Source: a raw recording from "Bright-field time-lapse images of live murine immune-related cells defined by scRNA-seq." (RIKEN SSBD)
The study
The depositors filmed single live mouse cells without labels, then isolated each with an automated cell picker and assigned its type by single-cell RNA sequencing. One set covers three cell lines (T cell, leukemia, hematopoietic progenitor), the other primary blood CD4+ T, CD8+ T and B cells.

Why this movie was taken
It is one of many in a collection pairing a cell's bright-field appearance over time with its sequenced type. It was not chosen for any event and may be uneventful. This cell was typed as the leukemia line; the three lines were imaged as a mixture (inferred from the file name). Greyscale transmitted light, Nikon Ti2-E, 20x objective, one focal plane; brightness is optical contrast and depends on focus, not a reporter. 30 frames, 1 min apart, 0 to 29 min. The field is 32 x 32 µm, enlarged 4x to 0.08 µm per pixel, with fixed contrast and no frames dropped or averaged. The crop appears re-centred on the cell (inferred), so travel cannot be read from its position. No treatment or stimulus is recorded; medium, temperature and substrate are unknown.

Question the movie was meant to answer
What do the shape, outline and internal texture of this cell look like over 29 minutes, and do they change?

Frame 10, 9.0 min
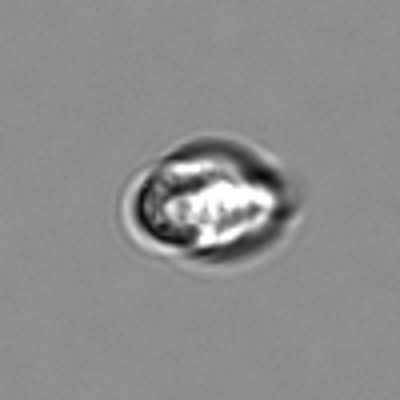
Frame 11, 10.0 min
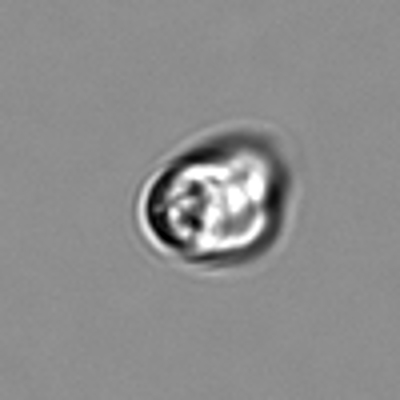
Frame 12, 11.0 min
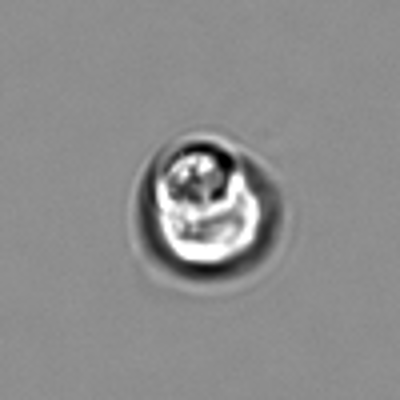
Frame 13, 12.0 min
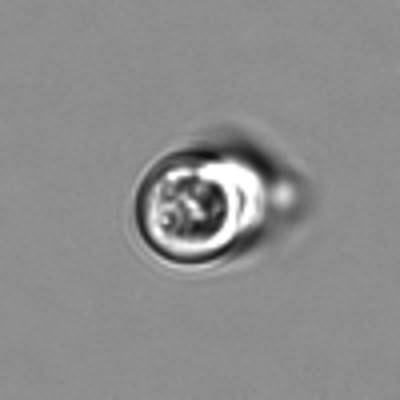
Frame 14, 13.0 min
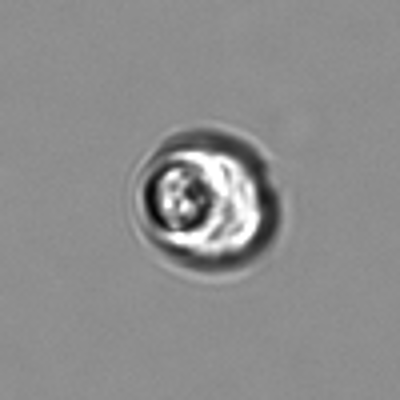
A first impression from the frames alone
The cell may stand on one anchored granular end and swing its body through the medium. Seen: from 9 to 17 min a granular end or region of about 5 to 6 µm is usually the sharpest part, with a bright outer edge like the early in-focus cell, while the rest glares inside a dark rim. From 18 to 23 min the granular rear still has the bright edge and the front still has the dark one. The focused end changes its direction from the body: one side at 9-10 min, a quarter-turn away at 11, back at 12-13, near the centre at 15, and roughly opposite sides at 17 and 18 min. Inference: one adhesive, uropod-like end stays near the focal plane while the body pivots above or below it, so a swing past vertical would flip its apparent side. If so, polarity was not lost from 9 to 17 min but seen end-on, and the apparent late gain in stability is mostly a change of view. The notes treat rolling and a lasting lobe separately and do not propose a fixed pivot.

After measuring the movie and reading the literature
Leukemia cell stands on one foot and swings
In one filmed mouse leukemia cell, a small granular end stayed within about 1.5 µm of one spot for the last 20 minutes while the rest of the cell, often out of focus, swung around it by up to 158 degrees in a minute.

For nine frames the cell looks like an ordinary crawling white blood cell. Between 8 and 9 min it becomes a glaring ball with a dark rim, inside which a granular patch stays sharp. The first reader proposed that this patch is a foot held in place while the body swings above it, and that the idea fails if, in uncropped data, the patch travels as far as the body.

What cannot be tested comes first: nothing here images contact with the dish or measures height, sampling is one frame a minute, and the pivot is one cell.

The travel test could be run. The re-centred crops carry a faint fixed background pattern, and correlating it recovers where each crop came from. The result does not come from the cell's own halo: with all pixels within 5 µm of the cell excluded, 200 of 204 frame pairs give the same shifts, and unrelated movies do not register.

In these coordinates the granular end stays within 1.5 µm of its median in 20 of 21 frames from 9 to 29 min, while the body moves further in 19 of 20 steps. RMS spread is 0.86 µm for the lobe and 5.2 µm for the body, which turns by 158 degrees between 17 and 18 min. Glare rises as the body projects over the lobe, as tilting predicts.

Some measurements count against it. A detector without position information agrees in 17 of 21 frames but misses in 4 of the 8 earliest, glaring ones, so lobe identity is least secure there. The bright outer edge is absent in frames 14 and 16. Swings do shrink after frame 24, so late steadiness is not only a change of view.

The spot lies under the cell in 29 of 30 frames. In frame 9 the outline has left it by 4.5 µm, with faint streaks toward it, and in frame 10 the cell is back. A tether is a guess from one frame.

Of three other movies that could be registered, one progenitor cell holds a dark lobe near one spot for about 20 min and then leaves, without lifting; this window was chosen after the fact. The other two cells hardly travel.

Seen: a fixed end and a swinging body. Inferred: that the end is adhesive and a uropod, and the body raised. A gripped particle is not excluded. The nearest opened precedent is Dictyostelium attached only by the tail and 'waving' (PMC3212573); T lymphocytes also have a rear-attached state (PMC8058417). What remains new is the case in a mouse leukemia line.

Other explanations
(a) Rolling or tumbling as a unit: about 3%. Predicts similar travel of both ends; body moved more in 19/20 steps. (b) Different parts come into focus in turn: about 4% for the whole span, about 10% for frames 10-17, where the automatic detector misses in 4/8 frames; for 18-30 the dense granule and lobe are visible throughout. (c) Instrument focus drift: about 2%; lobe and body show opposite rims in the same frame. (d) Registration locked to the cell's halo: about 1%; tested by excluding pixels near the cell. (e) The lobe is a stuck particle or another cell's remnant that the cell grips: about 8-10%. Against: no separate sphere at the spot in frame 9, when the cell is off it, and a smooth join in frames 25-30. Other5's early frames and other2 show small round bodies attached, so this stays open. (f) The held end is the front: about 10%. (g) Flow or plate motion drives swings: not testable; swings in several directions argue against steady flow.

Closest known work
PMC3212573 (opened; Van Haastert 2011), nearest: Dictyostelium cells attached only by the tail, tail in the focal plane and unmoving, rest free in suspension and sometimes actively 'waving'; 5-10% of wild type, 83% of talinB-null. Same: geometry, behaviour, criteria. Differs: species. What is left as new: a case in a mouse leukemia line, quantified from re-centred crops. PMC8058417 (opened): T lymphocytes with VLA-4 adhesiveness greater at the rear, and a state with rear attached and front detached under flow. Same: rear-attached leukocyte. Differs: flow, coated surfaces, no free pivoting in the passages read. Not opened, abstracts only: PMC4928115 (rear tethers of rolling neutrophils under shear), PMC7010256 (CLL cells take polarised uropod shapes), PMC11520405 (out-of-focus immune cells in time-lapse).

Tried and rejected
Consecutive-frame registration alone left weak links (18-19, 23-24), so all pairs to lag 8 were used; the first mosaic failed on array size and was redone. My first reading that no other movie repeats it came from a common-footprint test that does not discriminate; the patch test overturned it for other5. A double streak stationary in frames 1-9 could be a substrate scratch or a retraction fibre. The glare correlation has no height calibration, and overlap of lobe and body could add to it. Lobe centres were marked by one reader. All 10 searches were used.
Could processing have made it? Re-centring hides travel but cannot create a fixed lobe, since the recovered path uses background only. Enlargement and fixed contrast saturate the glare but do not move objects. No frames were averaged. If the pattern is camera-fixed, stage jitter is included, which would blur a fixed point rather than make one.

